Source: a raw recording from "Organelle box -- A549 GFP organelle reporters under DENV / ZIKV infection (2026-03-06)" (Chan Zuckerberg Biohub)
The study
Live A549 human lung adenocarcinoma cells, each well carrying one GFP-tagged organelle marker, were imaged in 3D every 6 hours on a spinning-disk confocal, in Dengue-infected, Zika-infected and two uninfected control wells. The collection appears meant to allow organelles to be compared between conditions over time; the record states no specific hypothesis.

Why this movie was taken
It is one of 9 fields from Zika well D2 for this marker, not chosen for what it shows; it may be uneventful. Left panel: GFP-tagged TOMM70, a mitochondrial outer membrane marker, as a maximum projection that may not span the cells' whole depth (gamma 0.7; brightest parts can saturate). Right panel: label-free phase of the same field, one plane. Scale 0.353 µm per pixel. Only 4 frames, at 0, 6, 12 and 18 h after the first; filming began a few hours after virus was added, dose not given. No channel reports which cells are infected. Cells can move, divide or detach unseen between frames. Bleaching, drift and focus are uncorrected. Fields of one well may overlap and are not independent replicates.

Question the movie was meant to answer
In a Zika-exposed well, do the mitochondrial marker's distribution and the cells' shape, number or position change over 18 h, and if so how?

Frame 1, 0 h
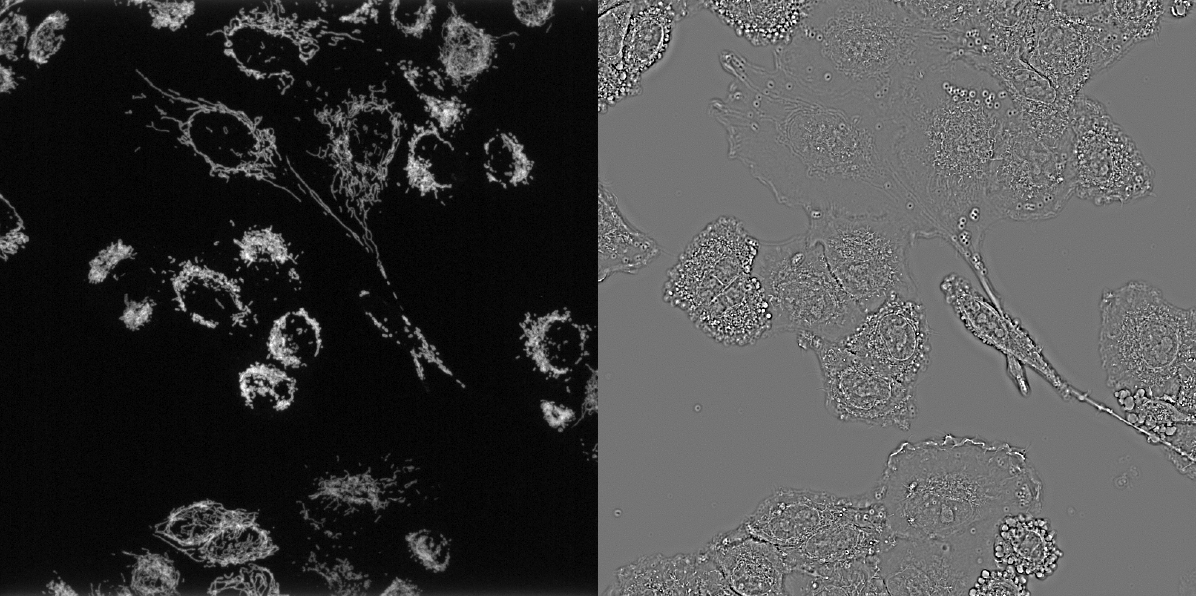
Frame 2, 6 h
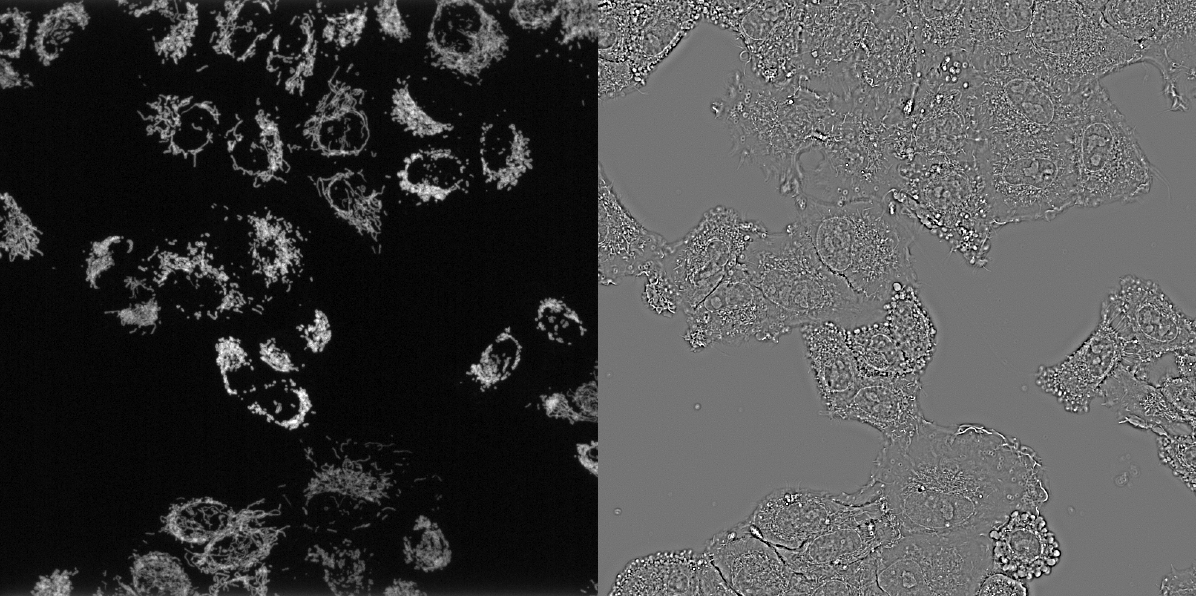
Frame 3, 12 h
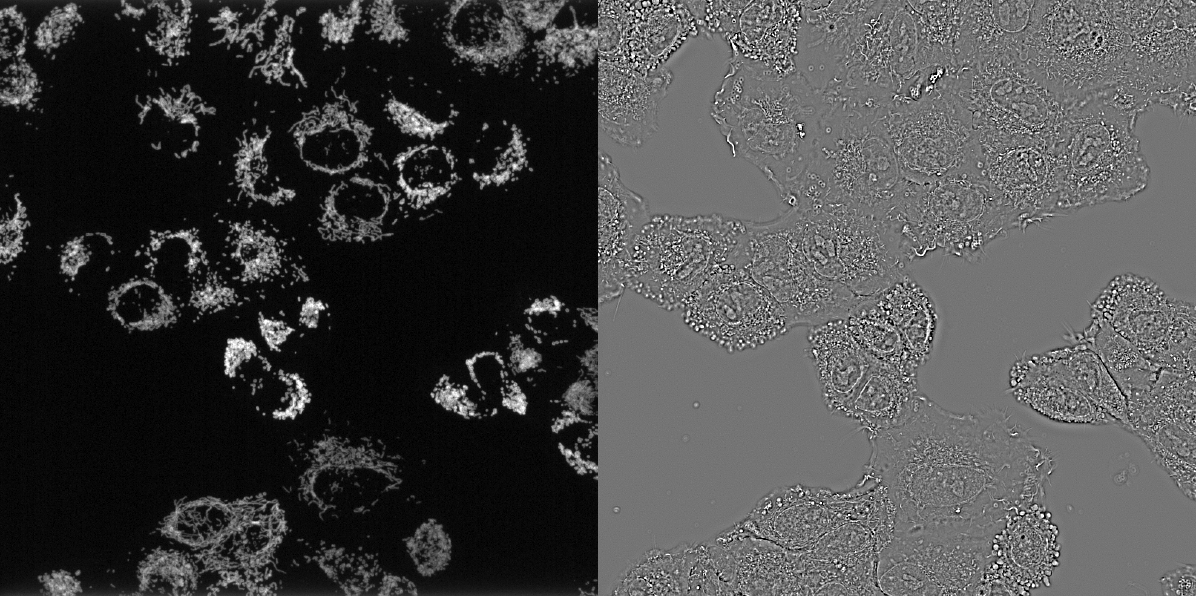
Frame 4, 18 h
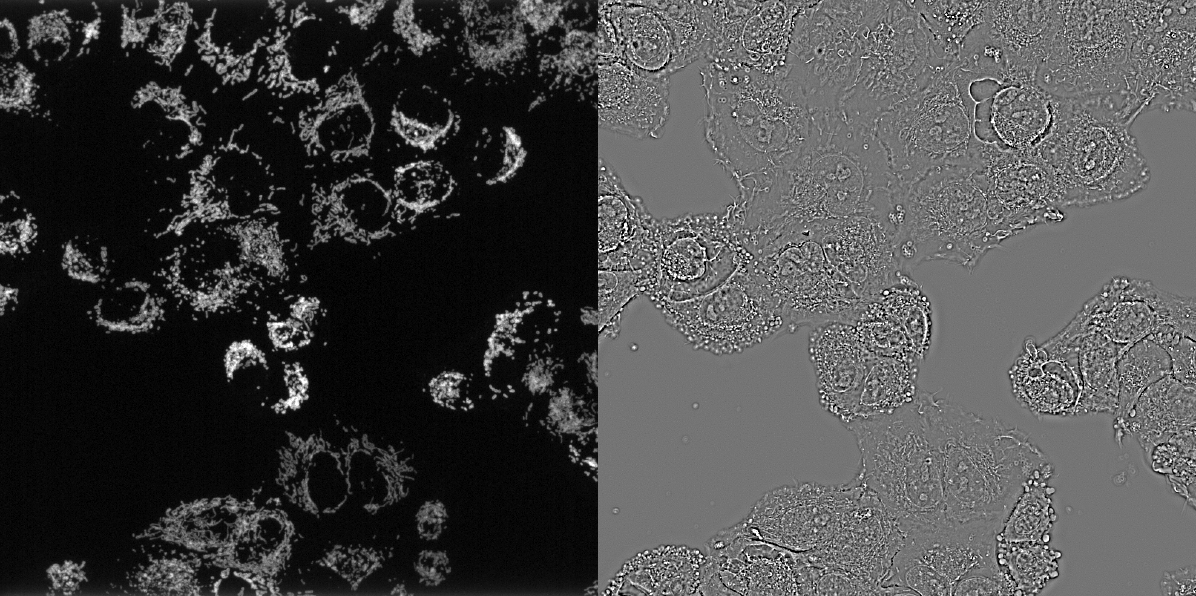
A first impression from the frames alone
Rounded bodies with clear lobes or clefts appear in separate islands within one 6 h interval. Seen: at 18 h, three cells in islands not all in contact have sharply outlined bodies beside clear lobes or a crescent that were absent at 12 h. A dark-edged crescent on the small central cluster may be a fourth, weaker case. Inference: similar timing without shared contact points to something common, such as infection stage, medium or handling, more than to a local neighbour effect. Established: Zika can cause ER-derived vacuolation in other cells, but blebbing, retraction and cell-in-cell contact also make clear compartments. The cells keep dense mitochondria, so they have not simply emptied or lysed.

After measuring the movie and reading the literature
Clear pockets beside condensed cells in Zika well
At the last time point (18 h), seven cells across the three fields examined from one Zika-exposed well had a compact body holding nucleus and mitochondria beside smooth clear pockets, and none was scored in two uninfected fields or one Dengue field; whether the virus causes this is untested.

Not run, because the material is not here: a second Zika well, an infection marker, the 3D stack, a membrane dye and faster filming. Cause and mechanism are therefore untested.

What is seen is a change in cell form. At 18 h three of the four cells the first reader named have a compact, sharply outlined body holding nucleus and mitochondria, beside smooth clear lobes or a crescent absent at 12 h. The fourth already had its crescent at 12 h and is rejected. The islands are not all separate: two of the three cells sit in groups that have merged by 18 h. In one cell the nucleus and mitochondrial cap can be followed from 6 h, so that body is the cell itself and not a swallowed neighbour.

The picture recurs. Of 105 shuffled patches from six movies, ten were scored positive, all from Zika fields at 18 h, and they make seven cells: three, two and two in three of three fields. None of eight non-Zika patches at 18 h, and none of 72 earlier patches, was positive. Scoring was not truly blind and the detector offered more Zika patches. Three fields of one well against three fields of two wells cannot separate virus from well.

Several measurements cut the other way. Long bright edges favour Zika at 18 h (7, 6, 7 against 0, 1, 2), but long dark edges do not separate it from Dengue (6, 4, 4 against 4), and dividing cells give as many bright edges in an uninfected field at 0 h. GFP fell in four of five clear zones, but also in three of five bodies, and one zone was already nearly empty of mitochondria at 12 h. Zone texture does not match open medium, and a low-texture test found nothing.

A global focus jump, drift or bleaching is unlikely. Maximum projection limits what GFP says about place, and a single phase plane cannot tell a gap from a bleb or vacuole. Six-hour sampling makes the onset look abrupt.

My best reading, held at about 45%, is early virus-linked contraction of the cell body leaving fluid-filled gaps or clear blebs. ER vacuoles, known for Zika in other cells, lytic ballooning and well handling remain open.

The record reports no morphology and has no paper. The nearest paper opened describes shrinkage and blebbing of Zika-infected A549 lacking RIG-I. What is left as new is the clear pocket beside a mitochondria-holding body, a modest addition to known cytopathic change. The archive's 3D phase stack and other marker wells could settle it.

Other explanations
1. Giant ER-derived vacuoles, as in Zika paraptosis-like death (about 20%). For: clear, smooth, lobed; reported for Zika in other cells (review); zones not as flat as medium. Against: few, peripheral pockets, while paraptosis fills the cytoplasm with many vacuoles (established knowledge). ER not imaged.
2. Ballooning blebs of lytic or pyroptotic death (about 15%). For: clear lobes outside a condensed body; GSDMD cleavage in Zika-infected A549; GFP falling in some bodies. Against: textured nuclei and visible mitochondria. No integrity dye.
3. Well-specific handling, medium or evaporation (about 12%). For: every positive cell is in one well, at the last frame. Against: nothing alike in two other wells on the same schedule; only a second Zika well can exclude it.
4. Cell-in-cell engulfment (about 5%). For: ring with crescent in the left cell. Against: the followed cell carries its own nucleus and mitochondrial cap; not excluded for the others.
5. Mitotic rounding, or a focus or plane change making old borders visible (about 3%). Against: control mitotic cells are whole-cell spheres; global focus measures are nearly stable. A change of plane local to one cell cannot be excluded from one phase plane.

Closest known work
Nearest opened: PMC7349056 (passages). Zika-infected A549, RIG-I knockout, show shrinkage and membrane blebbing with apoptosis; wild-type cells resist over 6 days at low dose. Same: virus, cell line, contraction and blebbing. Left as new: the sharply bounded clear pockets beside a mitochondria-holding body, seen live.
PMC6971992 (review, passages): cites Monel et al. 2017 (not opened) for massive ER-derived vacuoles and paraptosis-like death. Same: clear compartments with Zika. Differs: many vacuoles filling the cytoplasm.
PMC9845690 (passages): Zika cleaves GSDMD, tested in infected-transfected A549; death studied in glioblastoma. Possible mechanism; no such morphology in the passages read.
PMC13288479 (passages): one-sided perinuclear viral clusters in about 80% of Zika-infected A549 at 24 h; mitochondria on the same side shown for West Nile virus. Differs: no clear pockets in the passages read.
PMC11496782 (passages): label-free live imaging of JEV in Vero cells; convoluted membranes, no pockets in the text read.
PMC10165398 (passages): interphase cells rounding on partial loss of adhesion; no virus in the passages read.

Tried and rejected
Fourth site: rejected, present at 12 h. Low local texture as an automatic signature: failed, no consistent 12-to-18 h change. Long dark edges: do not separate Zika from Dengue at 18 h. Phase level as a test of gap versus vacuole: uninformative, the panel looks high-passed. A 'medium' GFP reference in a check fell on a cell and was discarded. Registration is dominated by cells, so it is only a coarse drift check. The first draft said the body kept its GFP; a check shows it fell in three of five sites, so that is withdrawn.
Projection and excerpting: GFP is a maximum projection, so depth shifts and overlap could alter zone and body GFP, and the mitochondria need not lie in the phase plane. The phase panel is one plane, so pockets could be cut or missed, and the reconstruction sharpens borders. The same processing applies to all movies and does not by itself explain an 18 h Zika-only pattern. Four frames 6 h apart make onset look sudden.
Not tested: second Dengue field, uninfected well A2, fourth listed Zika field (ZIKV_6), other markers, rate per cell.

